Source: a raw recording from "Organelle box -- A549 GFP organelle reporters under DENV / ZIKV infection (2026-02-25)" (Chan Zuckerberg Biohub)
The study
Live A549 human lung adenocarcinoma cells, each well carrying one GFP-tagged organelle marker, were imaged in 3D every 6 h on a spinning-disk confocal in two uninfected wells, a Dengue-virus well and a Zika-virus well.

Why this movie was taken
It is one of 9 fields from Zika well D1 with the EDC4 marker, in a collection made to follow organelles over time with and without infection; it was not chosen for what it shows. Left panel: GFP-tagged EDC4, a P-body marker, as a maximum projection that may not span the whole cell depth (gamma 0.7, fixed contrast, brightest parts can saturate). Right panel: label-free phase of the same field, one plane, reconstructed from brightfield. There are only 4 frames, at 0, 6, 12 and 18 h after the first; filming began a few hours after virus was added, exact delay and dose not given. Scale 0.352 µm per pixel. No channel reports which cells are infected. Cells can move, divide or detach unseen between frames; bleaching, drift and focus are uncorrected. Fields of one well may overlap and are not independent replicates.

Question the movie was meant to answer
Do the EDC4-GFP signal and the form, number or arrangement of the cells change over 18 h in a Zika-infected well, and does any change differ from uninfected wells?

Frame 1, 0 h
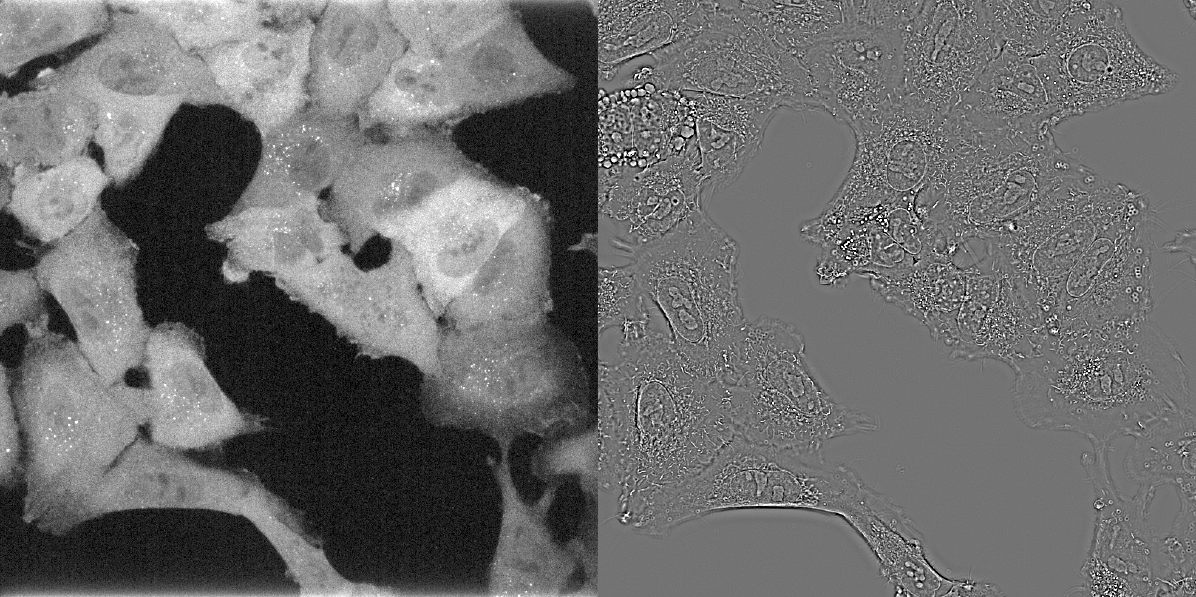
These A549 epithelial cells sort their mRNA between translation, storage and decay, and EDC4-GFP reports on part of that choice. EDC4 is a scaffold that brings the decapping enzyme DCP2 together with its partner DCP1 [PMC7279887]. It exchanges between a soluble cytoplasmic pool and P-bodies, condensates of translationally repressed mRNA and decay factors. Zika virus, a positive-strand RNA virus replicating on ER membranes, could disturb this balance. In other work, flaviviruses have disrupted P-bodies or recruited their proteins to viral replication sites [PMC3939463].

At this point both pools are present. EDC4 fills the cytoplasm diffusely, is weaker in nuclei and weakest in nucleoli, and condenses into small puncta that are probably P-bodies. Their number differs between neighbours: two dim cells beside the central gap hold many, clustered near the nucleus, while others show few. The diffuse level also varies, probably with reporter expression, so faint puncta may be hidden in the brightest cells.

The cells are mostly flat and spread in a patchy sheet, with ruffled free edges and intact nuclei. One cell at the upper left carries many refractile spheres, probably droplets or surface blebs; they leave no matching holes in the EDC4 signal, so they are not large fluid-filled vacuoles. A granular cell at the gap edge pushes out a bright, wrinkled protrusion, probably a ruffle. Droplet-laden, granular and ruffling cells also occur in the uninfected wells, so neither is a sign of infection. Because virus was added hours earlier, this is not an uninfected baseline.

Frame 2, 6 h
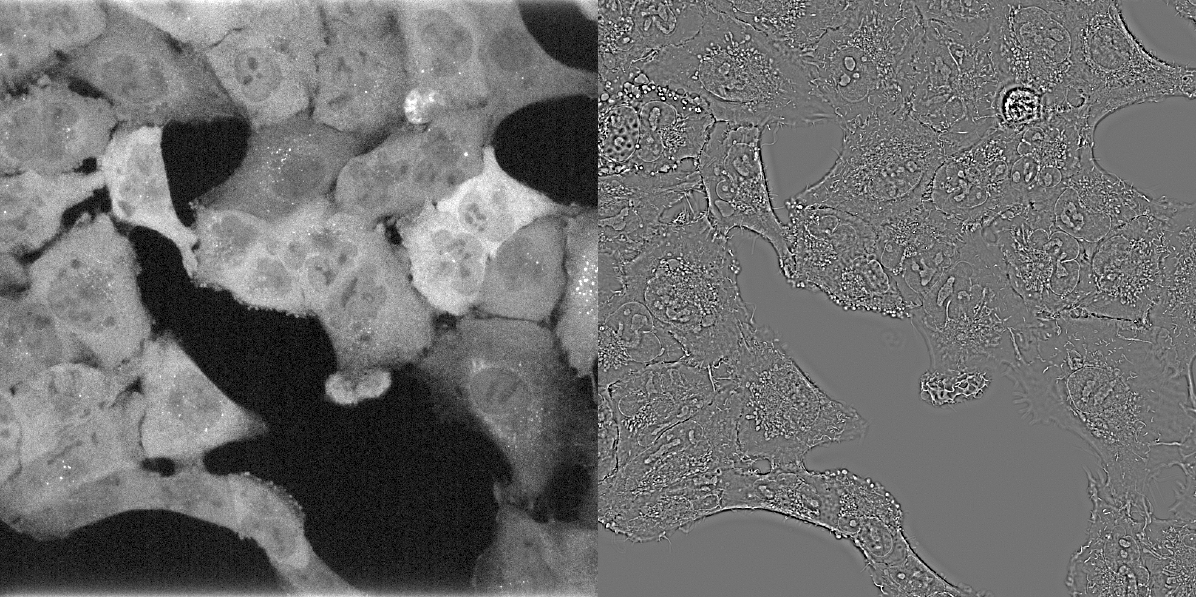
The sheet is still motile and probably proliferating, while EDC4 condensation weakens in most cells. A bright cell now spans the upper part of the central gap and touches the cells opposite, so crawling and spreading are closing that space. On the right, two smaller bright cells occupy the place of one large bright cell, probably its daughters from an unseen division.

The dim cell beside the gap keeps a thinner cluster of EDC4 puncta near the nucleus, whereas the large cells on the left show fewer or fainter ones. EDC4 may have returned to the soluble pool as P-bodies dissolved; cell replacement, focus or bleaching could also explain it. Puncta thin out over the same six hours in uninfected wells as well, so the fading needs no viral cause, and here it is not a complete collapse because some cells keep theirs.

A compact, granular, bright round body about 16 µm across, lying on the sheet at the upper right, is probably a dying cell or its remains. Whether Zika caused this is unknown, since cell death also occurs in uninfected cultures. The bright lobed structure at the gap edge is different: its folded surface joins the margin of a spread cell and matches the membrane ruffles of uninfected cells, so it is probably a motile edge folding back and concentrating cytoplasm.

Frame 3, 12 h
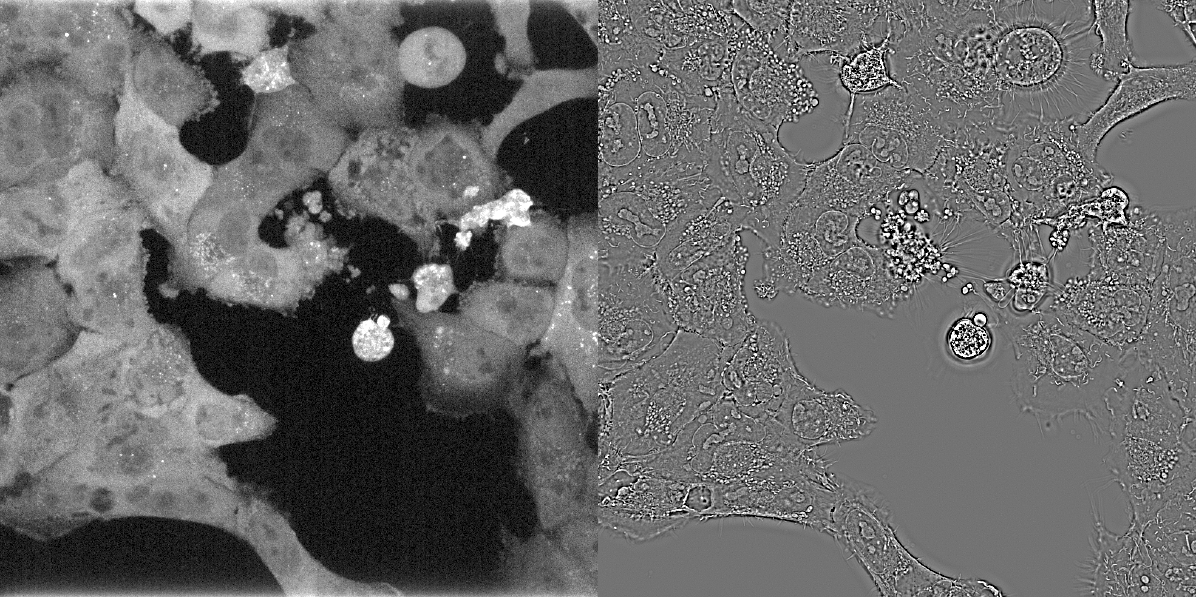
Cell death now outpaces repair on the right side of the sheet. The bright pair, probably sister cells, is gone, and where it lay are shrunken, granular bodies and fragments. A blebbed sphere lies in the gap, and a cluster of vesicles has replaced part of the bright central group. Death is not confined there: a shrunken, spiky, granular cell also hangs by thin strands at the edge of the upper gap. This looks apoptotic, although secondary lysis or another death pathway is possible. EDC4-GFP is probably bright in these bodies because shrinkage and rounding concentrate cytoplasm, not because P-bodies formed. Survivors stay spread around the new openings, and the left sheet remains continuous.

The smooth sphere at the top, about 23 µm across, has even EDC4 around an irregular dim centre with no nuclear outline, and radiating retraction fibres; it is more likely a mitotic cell than a dying one.

Beside the central loss, the neighbouring survivors have dense meshes of fine EDC4-bright grains next to their nuclei, unlike the few discrete puncta in the dim cell above. These could be clustered P-bodies, stress-related aggregation or cytoplasm squeezed between membranes. Another survivor has patchy areas without EDC4, and a cell at the lower left holds a sharply bounded vacuole about 8 µm wide, so vacuolation has begun. Zika could drive these changes, but infection is unmarked.

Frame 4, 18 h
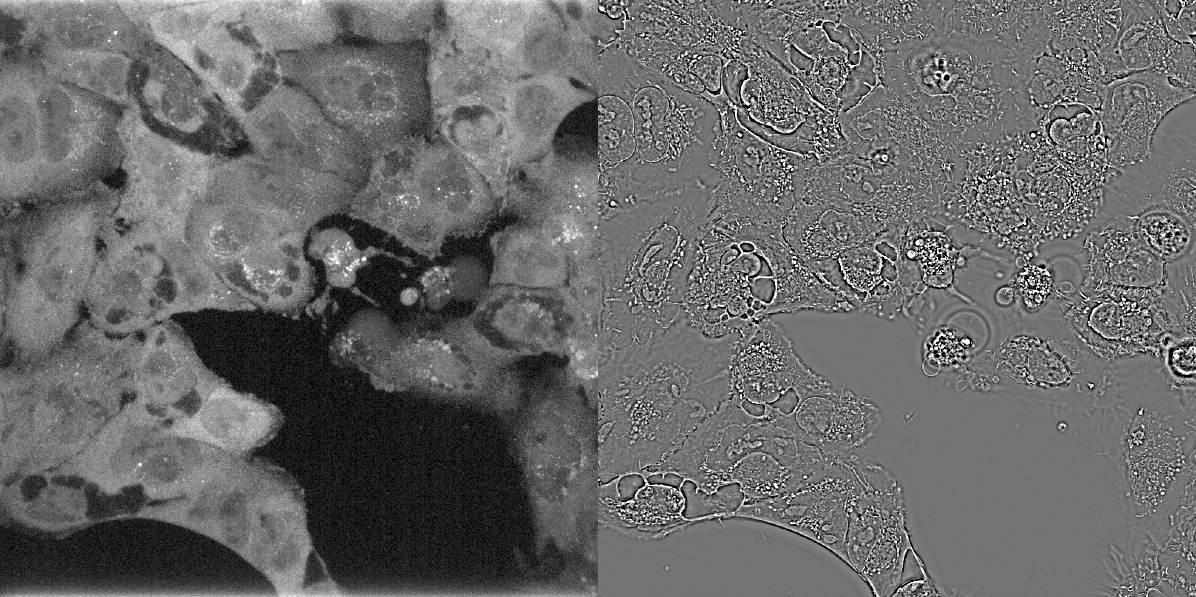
Many surviving cells have now become vacuolated, a more widespread change than the scattered deaths at 12 h. Large, sharply bounded compartments that exclude EDC4-GFP lie beside or curve around nuclei in at least seven cells across the sheet. Another field of this well has vacuolated cells at this time, whereas three uninfected fields show none like these. In other work, Zika induces ER-derived vacuoles and paraptosis-like death [PMC9555206], so infection is a plausible cause. Without an ER or viral marker, macropinocytic or endosomal swelling, or engulfed cells in the most ring-like cases, remain possible.

EDC4 grains also cluster more near several nuclei, including the central pair and cells on the right. This may be P-body or stress-related condensation, or cytoplasm crowded between organelles; in Zika-infected A549 cells, viral replication vesicles gather on one side of the nucleus [PMC13288479].

Two dying cells by the gap have ballooned: a smooth, dim blister holds dilute soluble EDC4 while the grains stay in the cell body. They lie close to two of the bright corpses of 12 h, one still beside a similar small satellite, so they are probably the same bodies, now swelling and losing EDC4. Water influx and membrane failure after shrinkage, as in secondary lysis, would explain this. Spreading neighbours have meanwhile closed most of the upper openings, raising cell cover from about 66% to 75% of the field. The rounded cell at the top is gone, its division unseen.

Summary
A549 cells divide their mRNA between translation, storage and decay. EDC4 supports decay by scaffolding the decapping machinery, exchanging between soluble cytoplasm and P-bodies. At 0 h, most EDC4-GFP was diffuse, with discrete puncta whose number varied between neighbours, in a patchy sheet of spread cells, one carrying refractile droplets or blebs. By 6 h, crawling cells were narrowing the central gap and puncta looked fainter in several cells, while one compact granular body suggested early death. At 12 h, death had opened new holes on the right and shrunk a cell by the upper gap, leaving EDC4-bright bodies; survivors held dense grains beside their nuclei, vacuoles had begun to appear, and a smooth rounded cell was probably in mitosis. At 18 h, large compartments excluding EDC4 lay around nuclei in at least seven cells, grains clustered near several nuclei, and two dying cells, probably corpses from 12 h, had ballooned. Survivors still covered most upper openings. Virus-driven ER remodelling could link these stresses, but the movie does not show that cause.

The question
Partly. Within this field, the cells clearly change: death is obvious at 12 h and widespread vacuolation at 18 h, while migration rearranges the sheet throughout. EDC4 also changes, from scattered puncta at 0 h towards clustered grains near some nuclei at 12 and 18 h, but unevenly.

Three uninfected fields from two wells give a limited comparison. Their sheets fill in over 18 h without clusters of corpses or similar vacuoles, whereas a second Zika field also becomes vacuolated. Puncta thin by 6 h with or without virus, so that early fading is not specific to Zika. Later they diverge: by 18 h puncta no longer stand out above noise overall in the uninfected fields, though a few cells keep some, while both Zika fields gain grains. A Dengue field keeps discrete puncta without this vacuolation. So late vacuolation, death and perinuclear grains differ from these controls, but with one Zika well, unmarked infection, denser control sheets and uncorrected bleaching and focus, Zika is a plausible cause, not a proven one. Net cell number cannot be judged because cells move, divide and detach unseen, and 0 h already follows virus addition.

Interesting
1. Vacuoles curve around nuclei in many cells at 18 h; at least one lower-left cell has a smaller one by 12 h. They could be swollen ER, as reported for Zika [PMC9555206], macropinosomes or engulfed cells. Vacuolation is certain, its origin unknown. Test with ER and endosomal markers, fluid-phase dextran and viral-envelope staining, in matched Zika and uninfected wells.

2. EDC4 grains gather beside nuclei in some survivors, including vacuolated ones. P-bodies may be clustering or being recruited near viral replication sites, which gather on one side of the nucleus in Zika-infected A549 cells [PMC13288479], or cytoplasm may be squeezed between organelles. Confidence in true condensation is low to moderate. Co-image DCP1A, G3BP1, double-stranded RNA and a free cytosolic fluorophore.

3. At 18 h, two dying cells have dim, smooth blisters containing dilute EDC4, while grains stay in the cell body. They lie where shrunken EDC4-bright corpses lay at 12 h, so shrinkage probably came first and water influx followed membrane failure, with large assemblies held back. Ballooning is fairly certain; the link to the earlier corpses is probable and the pathway unknown. Image every few minutes with propidium iodide and caspase-3 reporters, with and without caspase or necroptosis inhibitors.

